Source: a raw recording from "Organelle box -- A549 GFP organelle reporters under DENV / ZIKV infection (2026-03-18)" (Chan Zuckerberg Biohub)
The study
Live A549 human lung adenocarcinoma cells, each well carrying one GFP-tagged organelle marker, were imaged every 6 h in two uninfected wells, a Dengue virus well and a Zika virus well.

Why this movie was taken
It is one field of many in a systematic collection, not chosen for what it shows; for this marker there are 9 Dengue fields (well C4), 9 Zika fields (D4) and 17 uninfected fields (A4, B4). This one is from Dengue well C4. Left: GFP-tagged ATG101, a marker for autophagosome formation sites, as a maximum projection that may not span the whole cell depth, shown with gamma 0.7 and fixed contrast; the brightest parts can saturate. Right: label-free phase, one plane. No channel reports which cells are infected. There are 4 frames, at 0, 6, 12 and 18 h after the first; filming began a few hours after virus was added, dose not given. 0.353 µm per pixel. Cells can move, divide or detach unseen between frames. Bleaching, drift and focus are uncorrected, and fields of one well may overlap and are not independent replicates.

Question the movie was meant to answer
In a well given Dengue virus, do the ATG101-GFP signal and the cells' number, shape or appearance change over 18 h, and if so how, compared with uninfected wells?

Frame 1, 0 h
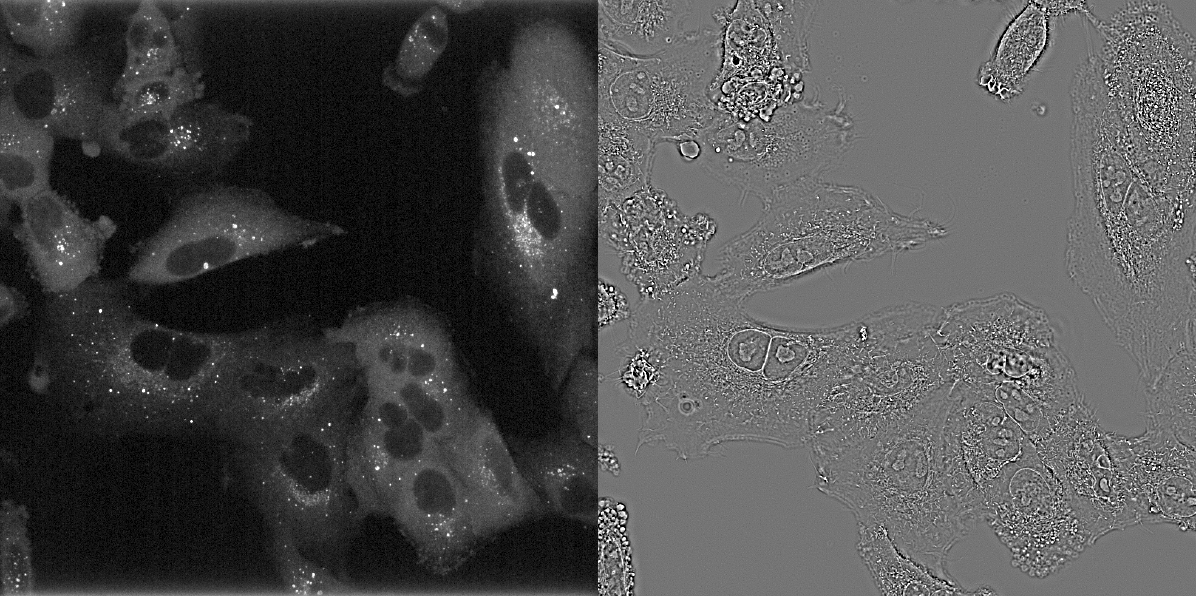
These A549 lung epithelial cells report where autophagy may be starting. ATG101 pairs with ATG13 in the ULK1 kinase complex, alongside FIP200. From other work, most of this complex is cytosolic until starvation or stress gathers it at ER-associated sites, where it helps launch the membrane that becomes an autophagosome. Dengue virus remodels that same ER into replication compartments, and in other studies it both exploits autophagy, including lipid droplet turnover, and blocks ER-phagy. The experiment asks whether infection shifts ATG101 between cytosol and puncta, or harms the cells.

A few hours after virus addition, the cells already hold both pools: ATG101-GFP fills the cytoplasm, leaves the nuclei dark, and forms puncta, often clustered beside the nucleus, though scattered through one broad binucleate cell. Fine dots could be initiation sites; the largest, brightest ones may instead be tagged-protein aggregates or lysosomal material. Diffuse signal varies between neighbours, probably from expression level and cell thickness.

Most cells are flat and spread in loose islands, several with two or lobed nuclei, while a few are compact and blebbed, suggesting stress or death. At this early stage neither puncta nor blebbing identifies infection, so this frame serves as a starting reference, not a pre-virus baseline.

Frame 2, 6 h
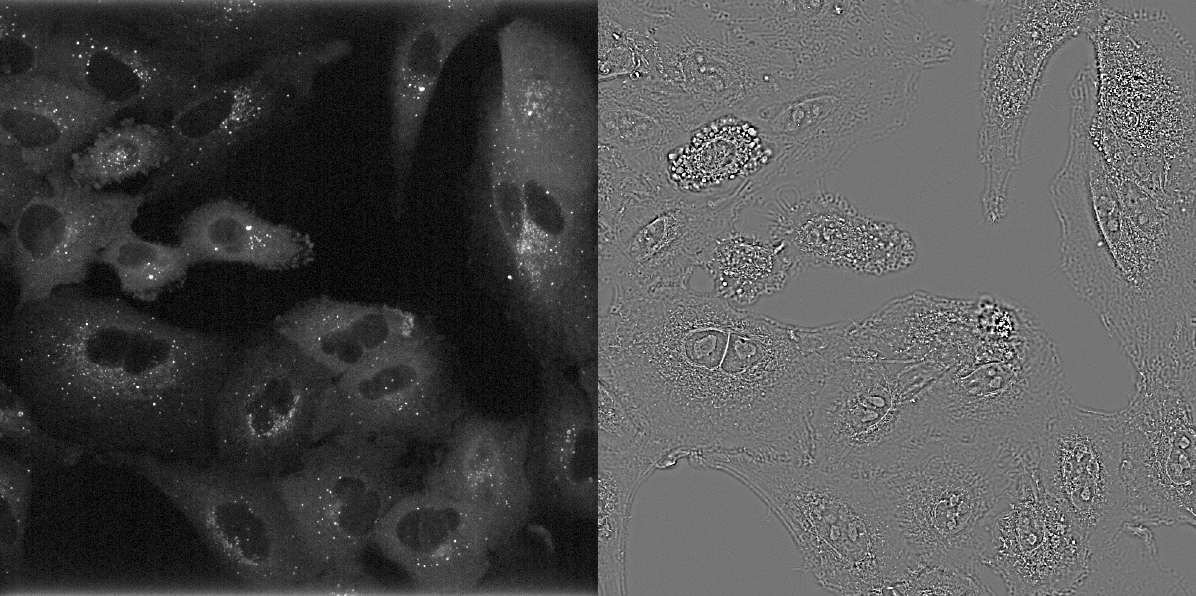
The cells spend these six hours moving and spreading into open ground, covering about 85% of the field against 72% before. ATG101 shows no shared shift from cytosol to puncta; its diffuse pool dims by about a fifth, probably because spread cells are thinner. The compact cell near the top edge has probably flattened into the long cell now there, so its rounding looks reversible, as after mitosis or weak attachment. The spindle-shaped cell in the gap is replaced by two smaller touching cells, each with a bright perinuclear ATG101 spot. They could be its daughters, or one could be a migrating neighbour; the division itself was not seen, and the group beside the gap gained no cell overall.

The two large binucleate cells keep both nuclei and stay spread. In the one at lower left, fine puncta now ring the nuclei a little more evenly, with fewer large dots farther out. ATG101 sites may have formed and dissolved meanwhile, since ATG13, its partner, stays at a site for minutes in other work (PMC9562894).

Blebbing persists in a few cells. Small refractile remnants beside the lower-left cell are gone, but cell number is about the same, roughly 22 against 23. A clump of coarse refractile granules, already over the lower-central cells at 0 h, now sits at their free edge with a patch of brighter ATG101-GFP, perhaps a fragment of a dying cell. Early Dengue infection could look this quiet, but uninfected cells also bleb and respread.

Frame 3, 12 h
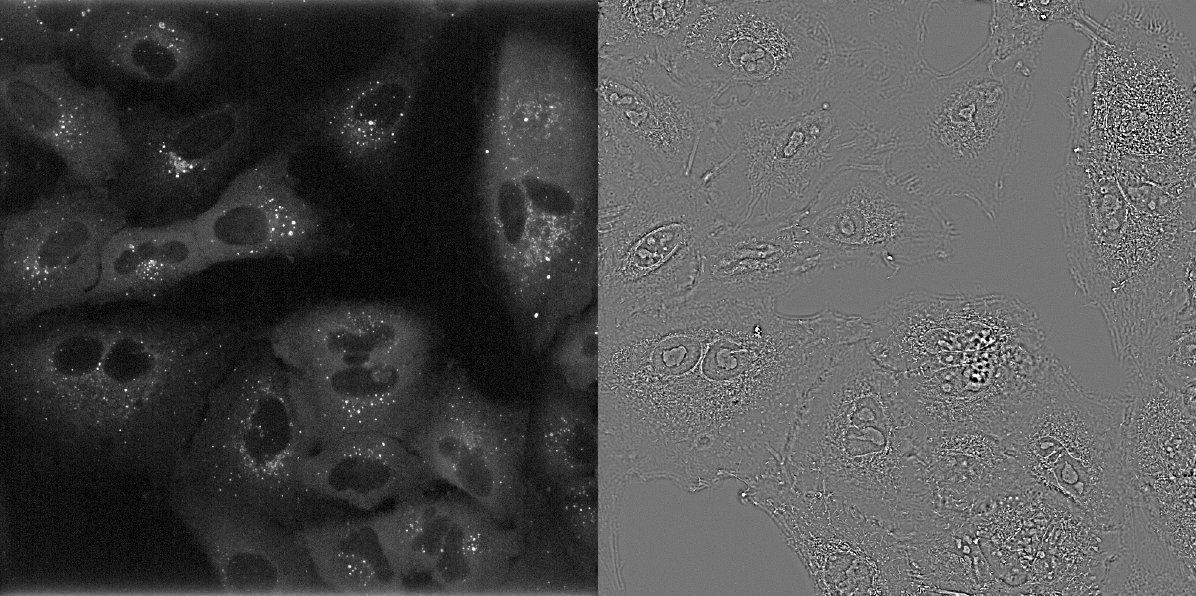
The cells recover a flat, adherent shape, so much of the earlier blebbing was probably reversible cortical contraction, perhaps after division or during attachment, rather than death as I first suggested. The touching pair in the gap is now smooth and spread. The strongly blebbed cell above them is no longer recognisable; it may have flattened, moved or detached.

ATG101 stays in both pools, but the puncta are regrouping cell by cell. The pair now has more numerous perinuclear puncta, on the gap-facing side of the nucleus in the leading cell. In the cell above, they have gathered into a dense cluster, while the lower-left binucleate cell shows a weaker ring. Transport toward the cell centre, new initiation sites or aggregation could each do this.

The smaller cell of the pair now shows a three-lobed nucleus, possibly from faulty division. The coarse refractile granules have moved from the cell margin to lie over and between two lower-central nuclei, where a rounded patch of ATG101-GFP overlaps the lower nucleus. Engulfed cell debris would fit, but vacuoles or a fragment riding on top of the cell are possible. None of this identifies Dengue infection.

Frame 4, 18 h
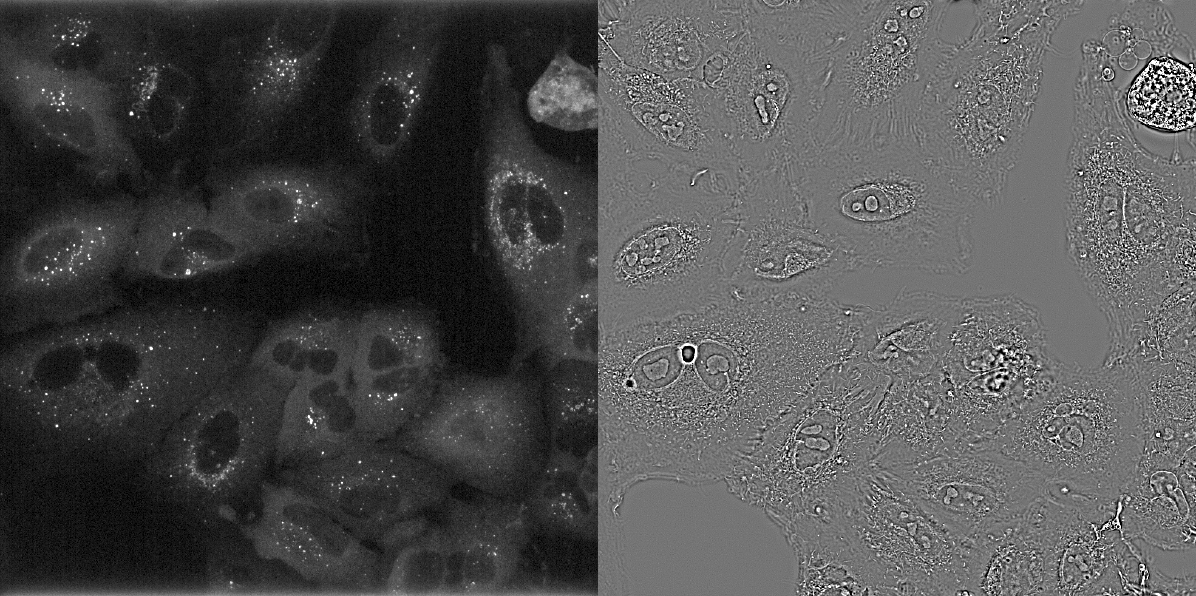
One cell has rounded up while its neighbours stay spread, so any damage here is local rather than a field-wide cytopathic effect. The granular cell body that overlapped the right-hand binucleate cell has probably contracted into this compact cell, though the transition was missed. Its ATG101-GFP is bright and patchy with no clear dark nucleus. Thickness alone could brighten it, so this need not mean more ATG101. The coarse interior and nearby vesicles favour dying, but mitosis remains possible.

The binucleate cell left behind now has fine puncta around both nuclei, densest about one of them, where before they lay mostly on one side; the departure of its thick neighbour may have let it respread. The lower-left binucleate cell keeps scattered puncta in about the same number, so the two cells share no ATG101 response. It has gained two refractile bodies beside its nuclei, the larger about 5 µm across and free of ATG101-GFP, as a vacuole or lipid droplet would be. Similar bodies lie beside the nuclei of a multinucleate uninfected cell, so they do not point to virus.

The smaller cell of the pair now appears to have one indented nucleus, weakening my faulty-division suggestion. Dengue could contribute to any of this, but nothing here exceeds what uninfected cells show.

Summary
ATG101 works with ATG13, FIP200 and ULK1 to start autophagosomes. In other studies, stress gathers this mostly cytosolic complex at ER-associated sites, which come and go within minutes. Frames 6 h apart therefore show where ATG101 sits, not autophagy rate.

At 0 h the A549 cells held diffuse cytoplasmic ATG101-GFP, dark nuclei and puncta, and several cells were compact or blebbed. By 6 h some had moved or respread, and two small cells occupied the place of one spindle-shaped cell. By 12 h most cells were flat, so much of the early blebbing was probably reversible, and puncta had clustered beside some nuclei. At 18 h several upper cells kept coarse juxtanuclear puncta, the right-hand binucleate cell had puncta around both nuclei, and the lower-left one kept scattered puncta. The granular neighbour of the right-hand cell had probably become the round, bright cell, either dying or in mitosis. Diffuse signal fell by about a sixth overall, mostly in the first 6 h, probably from thinning as cells spread.

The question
This movie answers the question partly. ATG101-GFP stayed both diffuse and punctate in all four frames. Bright puncta per covered area changed by about -9% over 18 h, against -11% to +2% in four uninfected fields, and the diffuse signal also stayed within their range, so no ATG101 response is evident. Cells spread from about 72% to 91% of the field; the uninfected fields went from 54-73% to 85-98%. Cell number stayed near 23 to 25, while one uninfected field roughly doubled. This field began more crowded than most, and another Dengue field filled much as the controls did, so one flat count is not evidence of a Dengue effect. Shape changed mainly toward flatter, less blebbed cells, with one clear rounded cell at 18 h; blebbed, rounded and multinucleate cells occur in uninfected fields too. I saw no widespread cytopathic effect. Infection is unmarked and there is no pre-virus frame. Counts and puncta per cell across all fields, with viral antigen staining, are needed.

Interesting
1. Binucleate cells persist. Two large cells keep paired nuclei from 0 to 18 h without visible division, fairly surely, though events between frames could be missed. They may be polyploid and arrested after failed cytokinesis. Uninfected fields also hold multinucleate cells, so this is probably a trait of the line. DNA content, p21 staining and faster imaging could test this.

2. Refractile material stays with the lower-central cells. Coarse granules are there from 0 h, sit at the cell margin with an ATG101-GFP patch at 6 h, and lie over the nuclei at 12 and 18 h; engulfed debris is my best guess. The lower-left cell separately gains two ATG101-free bodies by 18 h, vacuoles or lipid droplets, and an uninfected cell shows similar ones. Lipid dye, LAMP1 and membrane labelling with z-stacks would separate these.

3. Puncta differ in size and position. Coarse juxtanuclear dots in upper cells at 12 and 18 h may be lysosomal or aggregated tag, whereas finer scattered dots may be initiation sites. I hold this loosely. FIP200, WIPI2 and LAMP1 co-imaging, minute-scale tracking and ULK1 inhibition could distinguish them, with viral antigen staining to test any link to infection.

